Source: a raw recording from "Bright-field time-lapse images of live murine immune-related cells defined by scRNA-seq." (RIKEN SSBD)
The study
The depositors filmed single live mouse cells without labels, then isolated each with an automated cell picker and assigned its type by single-cell RNA sequencing. One set covers three cell lines (T cell, leukemia, hematopoietic progenitor); the other covers primary blood CD4+ T, CD8+ T and B cells.

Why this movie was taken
It is one of many recordings in a collection pairing each cell's bright-field images with its sequencing-defined type; it was not chosen for any event. This cell was assigned to the T cell line; the three lines were apparently imaged as a mixture (inferred from the file name). Single panel, greyscale transmitted light, Nikon Ti2-E, 20x objective, one focal plane. Brightness is optical contrast and depends on focus; there is no reporter. 30 frames, 1 min apart, 0 to 29 min, none dropped or averaged. The field is 32 x 32 µm, enlarged 4x from 100 x 100 pixels (0.08 µm per pixel as shown), so fine detail is limited. The crop appears to be re-centred on the cell in each frame, so travel across the dish cannot be read. No treatment is recorded; medium, temperature and substrate are unknown.

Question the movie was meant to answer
What do the outline, size and internal bright-field texture of this T-line cell look like over 29 min, and do they change?

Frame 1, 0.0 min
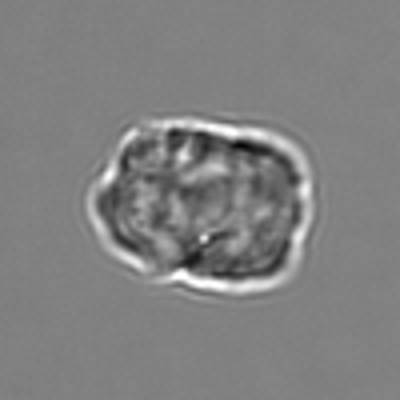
The subject is one living mouse cell that sequencing later assigned to a T cell line, filmed unlabelled, so its contrast comes from how membrane, nucleus and organelles bend light. In lymphoid lines generally, a large nucleus fills most of the cell, with mitochondria and vesicles in the remaining cytoplasm. An actomyosin cortex under the membrane sets the outline: contraction rounds or indents the cell, while local actin assembly or cortical release lets it bulge. The recording asks how stable that outline, size and internal texture are over half an hour without any recorded stimulus.

At the start the cell appears intact, its continuous refractile border enclosing a densely textured interior. It measures roughly 18 by 14 µm, large for a resting lymphocyte but plausible for a growing, cycling line. It is not a relaxed sphere: one end narrows to a blunt corner, and one long side is indented, with a dark cleft running inward to a small refractile granule, perhaps a lipid droplet or vesicle. The cleft could be a cortical fold, a nuclear indentation, or the boundary between two closely pressed cells or daughters; one focal plane cannot decide. No clear nuclear edge or mitotic plate is resolved, so the cell-cycle stage remains open.

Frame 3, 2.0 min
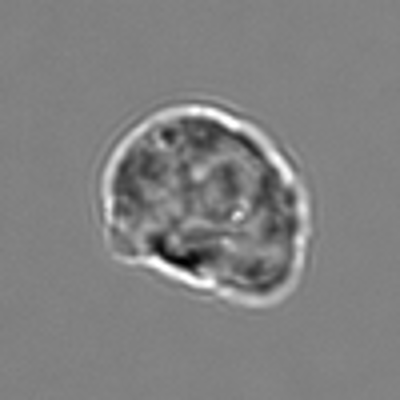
The cell is actively remodelling its cortex, changing shape within two minutes with no obvious change in projected size. The blunt corner is lost by 1 min, when the neighbouring border looks thin and irregular, as if membrane there were ruffling or blebbing. By 2 min that region has become a smooth, convex dome, while the indented side has straightened. The cell is still oblong, about 18 by 14.5 µm, but its long axis has swung by roughly 30°. Probably the cortex relaxed or actin pushed outward at the dome while tension flattened the opposite side; turning or rolling of the cell could contribute, since only one plane is seen.

The refractile granule has moved roughly 3 µm inward from the cleft and now appears as at least two adjacent spots, so it may be a small vesicle or droplet cluster carried by cytoplasmic flow or motors. The cleft no longer cuts inward, though a dark patch remains under the flattened side. This favours a transient fold over a boundary between two cells, without excluding the latter.

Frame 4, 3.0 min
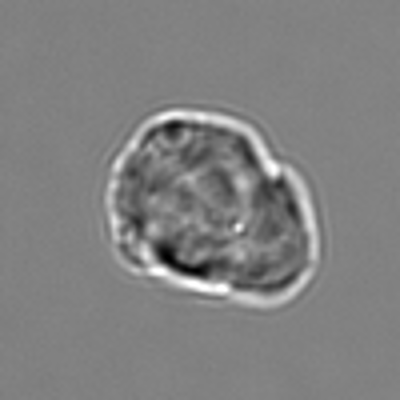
The cell has broken its smooth outline into two unequal lobes: a sharp notch, roughly 1 µm deep, now indents a side that was convex a minute ago. Beyond it, the smaller lobe bulges outward with a more even interior, while the cortex on the larger lobe's side has flattened. This fits a broad bleb, in which pressure from actomyosin contraction pushes cytoplasm out where the cortex is weak or detached, with the notch marking the edge of the firmer cortex. Actin-driven protrusion beside a contracting band is also possible.

The opposite side shows only a small step in its border, already present at 2 min, and no matching furrow, so cytokinesis is not supported. Two overlapping cells remain possible.

The refractile granule has shifted only about 1 µm and now appears as one spot, through clustering or loss of focus. The dark patch under the flattened side persists, so that region is steadier than the opposite cortex.

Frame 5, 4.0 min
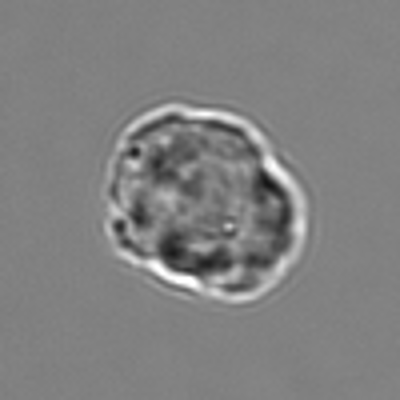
The cell is undoing the two-lobed shape within a minute. The sharp notch has opened into a shallow dent, and the smaller lobe has drawn in by about 1 µm to merge with a rounder outline. This suits a bleb in which actin and myosin reassemble under the membrane and pull it back; in other cells, blebs typically retract over about a minute or two. A cytokinetic furrow would be expected to deepen, so division is less likely still, although slight rolling could also soften the notch.

On the opposite side, the small step has become a low bulge about 3 µm long, bounded by a new shallow nick and containing dark spots. It is probably a minor bleb or ruffle, suggesting that cortical weakness shifts around the cell.

The refractile granule barely moves relative to the cell, so flow there is now slow. The dark patch under the flattened side has broken into several patches, through organelle rearrangement or a focus change.

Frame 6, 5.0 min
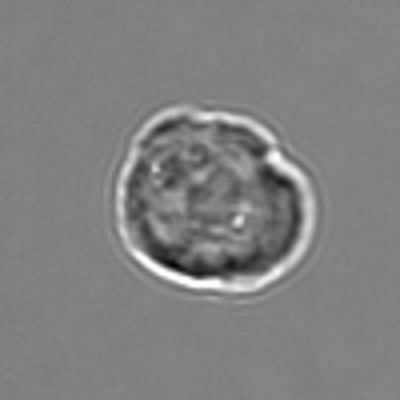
The cell is tightening its cortex again at the old notch while smoothing its opposite side. The dent, shallow at 4 min, is now a sharp nick with a bright refractile point, and the smaller lobe bulges beyond it once more. My reading of a retracting bleb was therefore premature: the indentation has stayed near one place for two minutes and re-deepened, which better fits a persistent band of actomyosin tension or a membrane fold. A faint inflection across the cell hints at a partial constriction, but it is too shallow to support cytokinesis. Two overlapping cells remain possible.

The minor bulge on the other side has gone within a minute, leaving a smooth convex border, as expected if the cortex re-formed there and pulled it in. The cell is about 1 µm shorter in one direction.

The main granule has barely moved, but a second refractile spot appears near the far cortex, where a dark spot lay before. Vertical movement through focus could explain that, so it need not be a new vesicle.

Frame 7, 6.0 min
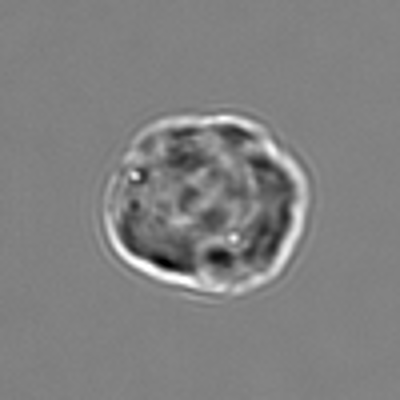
The cell is moving its active cortex to new sites. The notch has relaxed from a sharp nick to a shallow dent and lost its refractile point. Its alternation between sharp and shallow at roughly the same place suggests pulses of local contraction more than steady tension, although a fold tilting through focus could look similar. On the side away from the smaller lobe, the border has pushed out into a thin, faint convex edge, probably a low bleb or ruffle.

Along the flattened side, a pale rim about 3–4 µm across now surrounds a dark centre and interrupts the formerly continuous dark band, so this region is less steady than I suggested. It could be a bleb or ruffle seen partly face-on, or a vacuole; one focal plane cannot decide.

The second refractile spot persists, which favours a real granule. It and the main granule have separated by about 1.5 µm, so in-plane rotation of a rigid cell cannot explain their motion; cytoplasmic flow, transport or out-of-plane rolling could.

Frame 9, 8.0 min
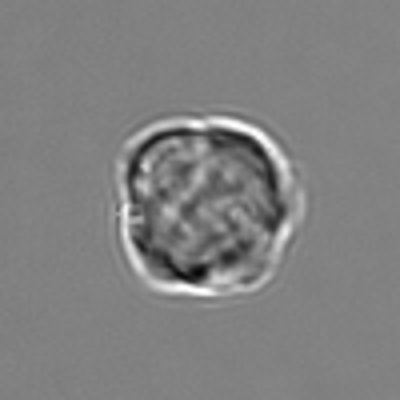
The cell is drawing itself into a more compact, many-cornered shape, so cortical tension probably now acts at several places. Its long axis shortens from about 16 to 14.5 µm by 7 min, then only slightly further, while the other stays near 14 µm. The thin edge opposite the smaller lobe has pulled in, consistent with a retracting bleb or ruffle, and indentations now separate low bulges around the outline. Several shallow dents without one deepening furrow again argue against cytokinesis.

By 8 min, a faint convex edge stands outside the dark inner border on the former smaller lobe's side. This could be a new bleb lifting off the older cortex, or a ruffle.

The main granule blurs into a ring at 7 min; by 8 min neither granule is sharp. Together with the more continuous dark inner rim, this suggests the cell has rolled or grown taller, although focus drift is possible. The smaller footprint therefore need not mean lost volume. The pale-rimmed feature at the flattened side has gone, making a stable vacuole less likely.

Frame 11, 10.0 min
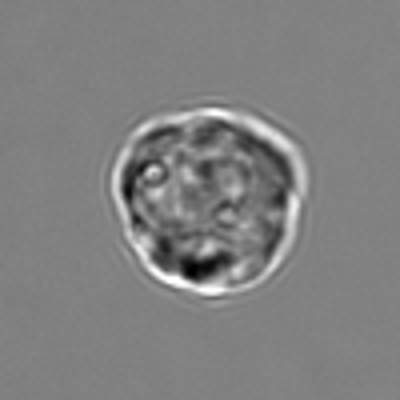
The cell inflates a small bleb and takes it back within two minutes. The faint edge on the former smaller lobe's side is followed at 9 min by a rounded knob projecting nearly 2 µm, slightly farther along the border. By 10 min the knob has merged into a broad shoulder, leaving a small step. This supports the bleb reading over a thin ruffle: pressure probably pushed cytoplasm through a weak or detached cortex, then actomyosin re-formed beneath the membrane and drew it in. Widening of its base may also have absorbed it.

The many corners have softened, and the footprint has regained about 0.5–0.8 µm in each direction, or roughly 5% in area. This weakens the idea of steady tightening and suggests that tension eases and shifts.

Two ring-edged granules are now distinct, probably returned to focus. The one nearer the cortex appears at 9 min within half a micrometre of the blurred spot seen at 8 min, so it is probably the same body; the other is harder to match. The cortical one moves a little over 1 µm inward between 9 and 10 min while the other barely moves, suggesting local transport or flow.

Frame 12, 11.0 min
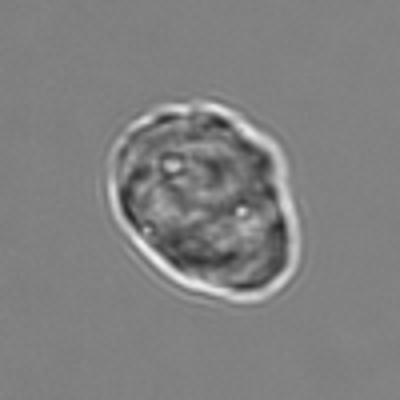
The cell breaks its near-round shape and elongates within a minute, from about 15.5 by 15 µm to roughly 18 by 13.5 µm. The broad shoulder where the knob merged has drawn in, leaving two shallow dents on that flank. The opposite flank has straightened, and one end now bulges as a smooth, rounded lobe. Probably actomyosin tension rose along both flanks and squeezed cytoplasm toward the less tense end. Actin-driven protrusion or tilting of the cell could give a similar outline. The flanks are not pinched by matching furrows, so cytokinesis remains unsupported.

The two ring-edged granules stay nearly 7 µm apart and shift together by 1–2 µm, partly because the crop re-centres. The interior between them therefore deforms little while the border changes strongly, placing this remodelling mainly at the cortex. A third small refractile spot appears beside the straightened flank, and the dark patch at the former flattened side thins to a band. Both changes could be internal rearrangement or movement through focus.

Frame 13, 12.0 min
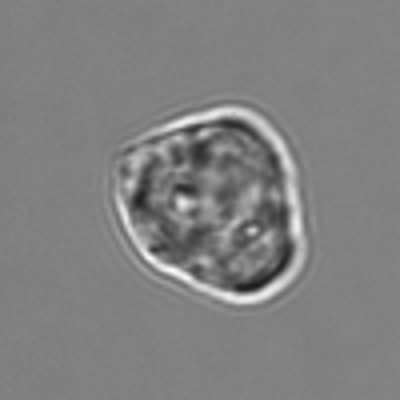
The cell redistributes its cortical activity and goes from a rounded oval to a wedge within a minute. The broadly curved end opposite the earlier lobe has narrowed to a blunt corner, with one adjoining side pulled straight and a thin, faint border at its tip. Meanwhile the twice-dented flank has filled out into a smooth curve. Probably tension rose along the straight side while the dented cortex relaxed, letting cytoplasm shift that way; a thin actin ruffle or membrane attachment at the corner is also possible. The shape recalls the blunt end at 0 min, but one frame cannot show lasting T-cell polarity.

The interior is less steady than at 11 min: the granule nearer the corner moves about 3 µm, the other under 2 µm, and their separation shrinks from roughly 6.6 to 5.9 µm. That suggests internal flow or out-of-plane rolling beyond simple re-centring. The third spot is no longer bright; a dark spot nearby may be the same granule out of focus.

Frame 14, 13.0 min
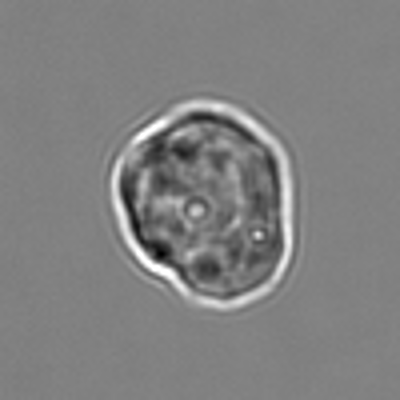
The cell gives up its wedge within a minute, and the blunt corner fills out into a rounded shoulder with a continuous, thick refractile border. Such quick loss argues against lasting polarity or firm attachment there; probably the straight side's tension eased and cytoplasm refilled the corner. The other side adjoining the corner, barely concave at 12 min, now carries a clear dent with a dark patch just inside it, consistent with contraction shifting to that site, although a fold or tilt could look similar. No opposing furrow matches it. The cell's overall proportions barely change, at about 14.5 by 17 µm, so cytoplasm has been rearranged along the border more than squeezed lengthwise.

The two granules approach by a further 0.6 µm, much as in the previous minute, so internal movement or rolling continues at a similar rate. The inner one now shows a symmetric dark ring, as a small sphere such as a droplet or vesicle would near focus. Beside the dent, a rounded dark body about 2.5 µm across appears, either a vacuole or an organelle entering focus. Pale arcs flanking the interior might mark a nuclear edge, but do not trace a closed outline.

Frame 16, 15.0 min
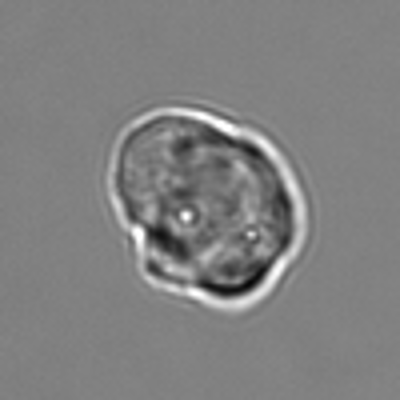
The cell moves from a single dent to two bulging regions, probably because weak spots in the cortex give way where tension was high a minute or two earlier. By 14 min the dent has filled to a nearly straight side, and a thin, faint edge stands outside the shoulder next to it. By 15 min that shoulder is a broad, smooth lobe with an even interior, and the dark patches that lay there have largely cleared. This suits a large bleb filled with organelle-poor cytosol, although rolling could also change the texture.

Beside the lobe, a sharp notch with a bright point borders a second bulge about 4 µm wide, near the filled dent. A dark band runs behind it, perhaps the older cortex left beneath lifted membrane, or a fold.

A shallow nick on the far flank now roughly faces the notch, but about 11 µm still separates them, so they more likely mark the lobe's base than a cleavage furrow. The granules draw together to about 4.6 µm, then return to 5.4 µm, suggesting back-and-forth flow or tilt. The rounded dark body has lost its outline, weakening the vacuole reading.

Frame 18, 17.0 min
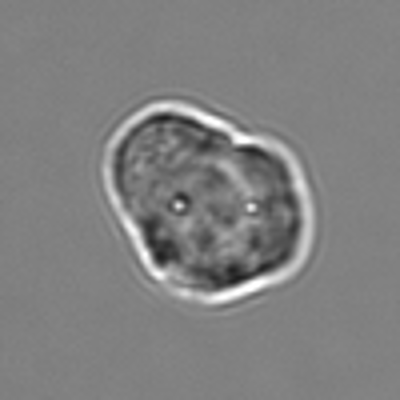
The cell flattens one bulge and tightens its cortex on the opposite flank. The small second bulge is shallower by 16 min and, by 17 min, has merged into a nearly straight side, leaving the dark patch just inside. This suits a bleb retracting as actomyosin re-forms beneath it. The shallow nick on the far flank becomes a sharp notch with a bright refractile point at 17 min, just as the notch that faced it disappears. The two sides thus alternate rather than close in together, and the lobe's base stays near 11 µm across, which again argues against cytokinesis.

The large lobe persists, but dark patches appear inside at 16 min, then a finer texture. Organelles have probably flowed in, or its depth in focus has changed, so my organelle-poor bleb reading is weaker.

The granules separate slightly, from about 5.4 to 5.8 µm, while the line joining them turns roughly 14°, mostly by 16 min. The outline's long axis turns about 10° in the same sense, so much of this may be the whole cell turning in plane, with only a small rotation of the interior beneath the cortex. A pale arc beside one granule persists, modestly favouring a nuclear edge, though it remains unclosed.

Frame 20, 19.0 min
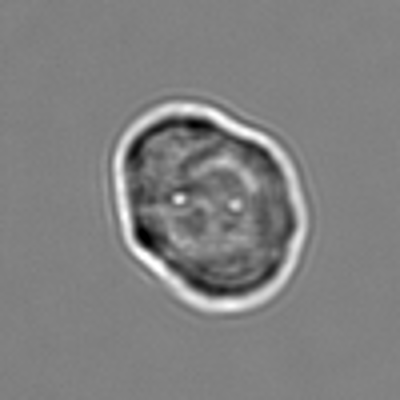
The cell briefly pinches the base of its large lobe, then lets it fill out again. By 18 min the far flank's sharp notch has opened into a shallow concavity, while a nick forms on the opposite side and the lobe narrows. Both sides are now indented at once, so my view that they simply alternate was too strict. The waist is still about 10 µm, and by 19 min the nick has become a straight side and the lobe has broadened. A transient ring or patches of actomyosin tension fit this better than a cleavage furrow, which should deepen. Tension probably then shifts to the flank near the persistent dark patch, which straightens beside a new corner.

The granules approach steadily, from about 5.8 to 5.0 to 4.5 µm, through internal flow or out-of-plane rolling. The pale arc, faint at 18 min, is longer and more curved at 19 min. This modestly strengthens the nuclear-edge reading, though a membrane fold is possible and the arc remains open. The thicker dark inner rim suggests a taller cell or a focus change.

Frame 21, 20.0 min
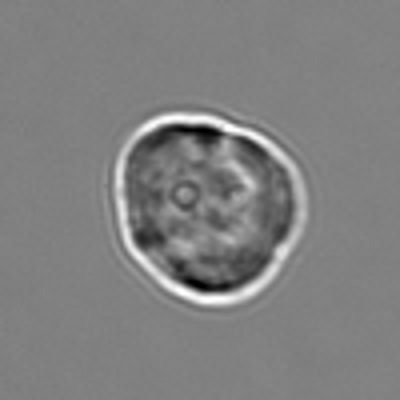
The cell becomes rounder within a minute, its longer dimension shrinking by about 1.3 µm to give a footprint near 16 by 14.5 µm. Tension has probably eased along the flank near the dark patch, where the corner formed at 19 min has softened into a broad curve. The far flank's concavity has filled to a small step, and a sharper nick with a bright point replaces a faint dent farther around that side. These look like brief local contractions or folds. No waist remains, so the pinch at 18 min was transient, as expected without cytokinesis.

One granule, a bright point at 19 min, is now a symmetric ring about 2 µm across, and the other can no longer be identified. Both were sharp together, so a uniform focus shift alone explains this poorly; rolling or internal flow probably moved them to different depths. The pale arc has become a shorter, kinked streak, weakening my nuclear-edge reading: a fold or a tilted nuclear surface would also fit.

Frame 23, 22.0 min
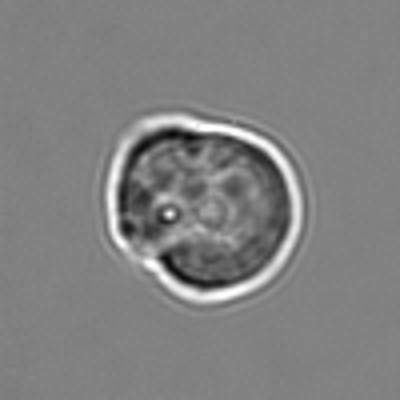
The cell concentrates its cortical remodelling near the persistent dark patch. By 21 min that rounded flank folds into a sharp notch with a bright point, and a lobe bulges beside it; by 22 min the notch is a broader dent about 1.6 µm nearer the dark patch and the lobe joins a smooth curve, while the nick farther round has vanished. Local actomyosin contraction beside a pressure-driven bleb fits, although a fold tilting into focus could contribute. The footprint keeps nearly the same area, and the shallow dip developing on the far side is not a matching furrow, so cytokinesis remains unsupported.

The main granule sharpens from a ring to a bright point, so it has probably shifted in depth. A fainter rounded body stays about 3.4 µm away at 21 and 22 min; it could be the lost granule out of focus or a nucleolus. The pale arc lengthens at 21 min, then fragments, while a pale band extends inward from the notch without crossing the cell. This favours a membrane fold over a boundary between two cells, and leaves the nuclear edge unresolved.

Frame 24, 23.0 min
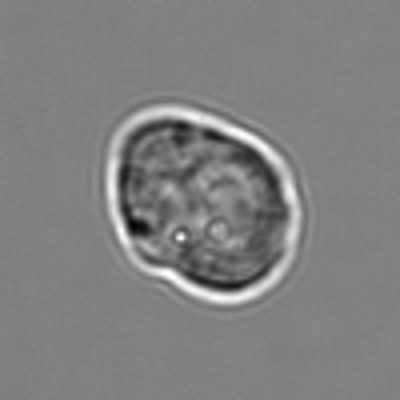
The cell relaxes the notch and stretches in one direction within a minute, its long axis growing by about 1.2 µm to just over 17 µm while the width falls by only about 0.5 µm, to near 13.5 µm. The dent has become a smooth, shallow concavity about 1.4 µm farther along the border, and a rounded lobe fills the stretch between it and the dark patch. Tension has probably eased there, letting cytoplasm refill the fold. The opposite flank straightens, but the small, even narrowing is not a local furrow. The pale band vanishes as the notch opens, further supporting a fold.

The main granule and the fainter body both move toward the dented flank, by about 2 and 1.5 µm, while the dark patch shifts less than 1 µm in another direction. Re-centring alone cannot do that, so internal flow or rolling is likely. The fainter body now has a crisp ring, favouring the lost granule returning to focus over a nucleolus.

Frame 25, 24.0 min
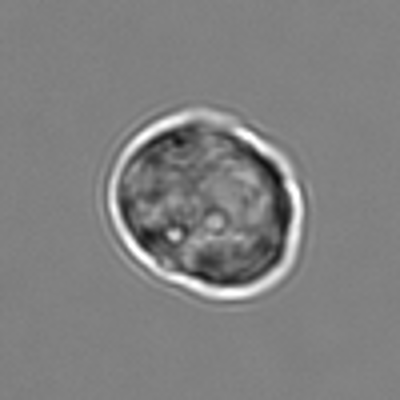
The cell takes back its one-minute stretch, shortening by about 1.2 µm to near 16 µm along the former long axis while the width across it stays near 13.5 µm. Most of the loss is at the rounded end on the dark patch's side of the cell, which has drawn in, so cortical tension probably rose there. The neighbouring concavity has nearly straightened rather than deepened, again unlike a furrow.

Activity now appears on the opposite flank: a short stretch of border pushes out as a thin, faint edge ending in a sharp step, with a small nick farther along. This resembles an early bleb or ruffle beside a contracting cortex, though one frame cannot separate them.

The smaller footprint need not mean lost volume. Both granules have softer centres, which fits a slightly taller or tilted cell, or focus drift. They move less than 1 µm and separate only from about 3.1 to 3.5 µm, while the dark patch fades and shifts toward the main granule, so internal flow has probably slowed.

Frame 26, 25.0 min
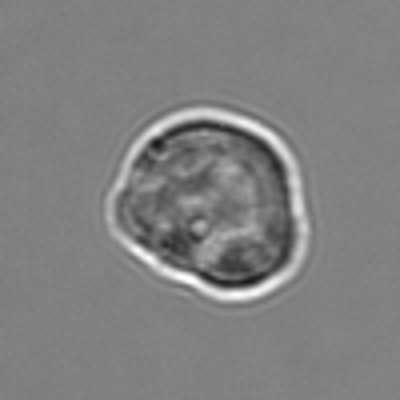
The cell shifts its cortical activity again. The thin edge and sharp step seen at 24 min are gone, replaced by a smooth dome with a thick, continuous border and dark inner rim. Loss within a minute fits a small bleb or ruffle being absorbed, but cannot decide between them. Meanwhile the end nearest the main granule pushes out a low lobe about 4 µm wide, with a shallow nick on one side, and a weaker bulge appears at the far end. The adjoining flank, nearly straight before, is slightly dented again. Local tension there probably displaced cytoplasm toward both ends; the width stays similar and no opposing furrow forms.

One granule remains a clear ring, with a fainter spot about 2.8 µm away. If these are the earlier pair, both moved 1–1.5 µm toward the new lobe and the brighter one left focus. A dark spot under the domed border slides nearly 2 µm along it, suggesting internal shear or rolling. The pale arc runs inward from the dent again, favouring a fold, though a nuclear edge remains possible.

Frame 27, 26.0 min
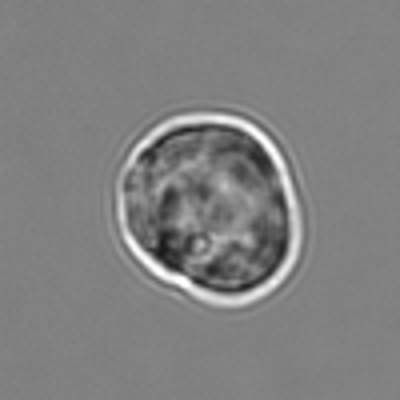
The cell reabsorbs both end bulges within a minute and becomes more compact, shrinking from about 16 to 14.7 µm between those ends while staying near 15.5 µm across. The lobe nearest the granules and its flanking nick have merged into a smooth, thin border. Its rapid loss suits a bleb drawn in by re-formed actomyosin, although a ruffle or tilt is possible. The dent on the adjoining flank persists as a slightly sharper nick with a bright edge, so tension probably remains local there; the opposite border stays convex, unlike a cleavage furrow.

The ring-edged granule, probably the fainter body of earlier minutes, moves about 1.3 µm toward the dented flank and now shows a crisp dark ring; the other spot, probably the former main granule, is lost, perhaps to another depth. The dark spot under the dome slides about 1 µm farther, supporting continued shear or rolling. Pale arcs now partly bracket a mottled centre about 9 µm across. They could mark a nuclear edge, but the outline remains open, while the arc from the dent has fragmented.

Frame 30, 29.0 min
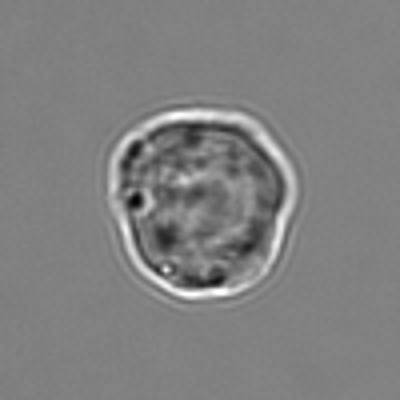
The cell moves its cortical activity to new sites while its footprint stays near 15 by 15.5 µm, slightly smaller at 28 min. By 27 min the nick has smoothed into a nearly straight side, suggesting that local tension eased. At 28 min a bulge about 3 µm wide pushes out roughly 9 µm from the old nick, with a faint dark line behind it and a dark spot at each end, as expected if membrane lifted off older cortex. By 29 min it has merged into a broader shoulder, and a pale-rimmed dark body lies just inside it. The opposite flank now has a corner, a dent and a pale, even, thin-edged region, probably another bleb. The dents remain nearly 13 µm apart, so this is not a furrow.

The granule blurs at 27 min. A bright point beside the cortex at 28 and 29 min may be the same one, carried over 3 µm by flow or rolling. The nuclear edge stays unresolved.

Over 29 min, outline and texture changed almost every minute without division, fragmentation or a lasting front, although from 11 min the cell's long axis kept much the same orientation. Cortical contraction and blebbing fit best, though their cause is unknown.

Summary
This T-line cell appears to behave as a pressurised cell under a contractile cortex whose tension keeps shifting. In other cells, actomyosin contraction indents the surface and drives cytoplasm out as blebs where the cortex is weak or detached; a cortex then re-forms beneath and pulls them back over one to two minutes (PMC4632591). That would explain most changes here, although nothing molecular was labelled.

The cell began elongated and cleft, about 18 by 14 µm, and lost its blunt corner by 1 min. A notch sharpened and relaxed near one site from 3 to 6 min, and the cell was nearly round at 7–10 min. A knob bulged and merged into the outline between 9 and 10 min. The cell elongated abruptly at 11 min, a wedge lasted about a minute at 12 min, and a large lobe was briefly pinched at its base at 18 min. It rounded at 20 min, a flank folded at 21–22 min, and a one-minute stretch followed at 23 min. Granules moved relative to one another throughout, through flow, transport or rolling. The cell ended near 15 by 15.5 µm, rounder, undivided and with an unbroken outline.

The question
The movie answers this partly. Outline clearly changes: the cell is oblong and cleft at 0 min, nearly round at 7–10 min, oblong again at 11–19 min, notched at 22 min and rounder at 29 min. Projected size moves by about 15% without steady growth: roughly 205 µm² at 0–3 min, 175–185 at 7–8, 205–210 at 17 and 175–185 at 28. It is larger when the cell is elongated and smaller when it is round (correlation about 0.8), as expected if the cell flattens and then stands taller at similar volume, though rolling would also fit. Volume cannot be read, because height is unknown. From 11 min the long axis keeps nearly the same orientation (spread about 13°) while the features at its ends come and go. Texture also changes as granules and dark patches appear, sharpen and vanish, but one focal plane cannot separate reorganisation from rolling or focus drift. The nuclear edge and cell-cycle stage remain unresolved. One cell cannot show what is typical of the line; another T-line cell and a progenitor cell from the collection also dent, bulge and round up, so this behaviour is neither unique to this cell nor confined to T cells.

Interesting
1. Indentations recur near one site for a few minutes (3–6 min, then 21–26 min on the flank near the dark patch, where dents also came at 13 and 15–16 min), then activity moves elsewhere. The cortex may pulse locally before tension redistributes. I am moderately confident of the pattern but less so of the mechanism. Imaging labelled actin and myosin every few seconds, with and without ROCK or myosin II inhibition, would test it.

2. Granules changed separation (about 6 µm at 12 min, 4.5 µm at 19 min) while the border reshaped. Cortical contractions may stir the cytoplasm, but rolling is an equally serious explanation. Fast z-stacks with lipid-droplet and lysosome dyes, plus microtubule disruption, could separate flow, transport and rolling.

3. Dark bodies, some pale-rimmed, appear near the cortex at 6, 13–14 and 29 min. They could be vacuoles, small blebs seen face-on, or droplets out of focus. My confidence in any identity is low. Z-stacks with a membrane dye, a fluid-uptake tracer and a lipid dye would distinguish them.

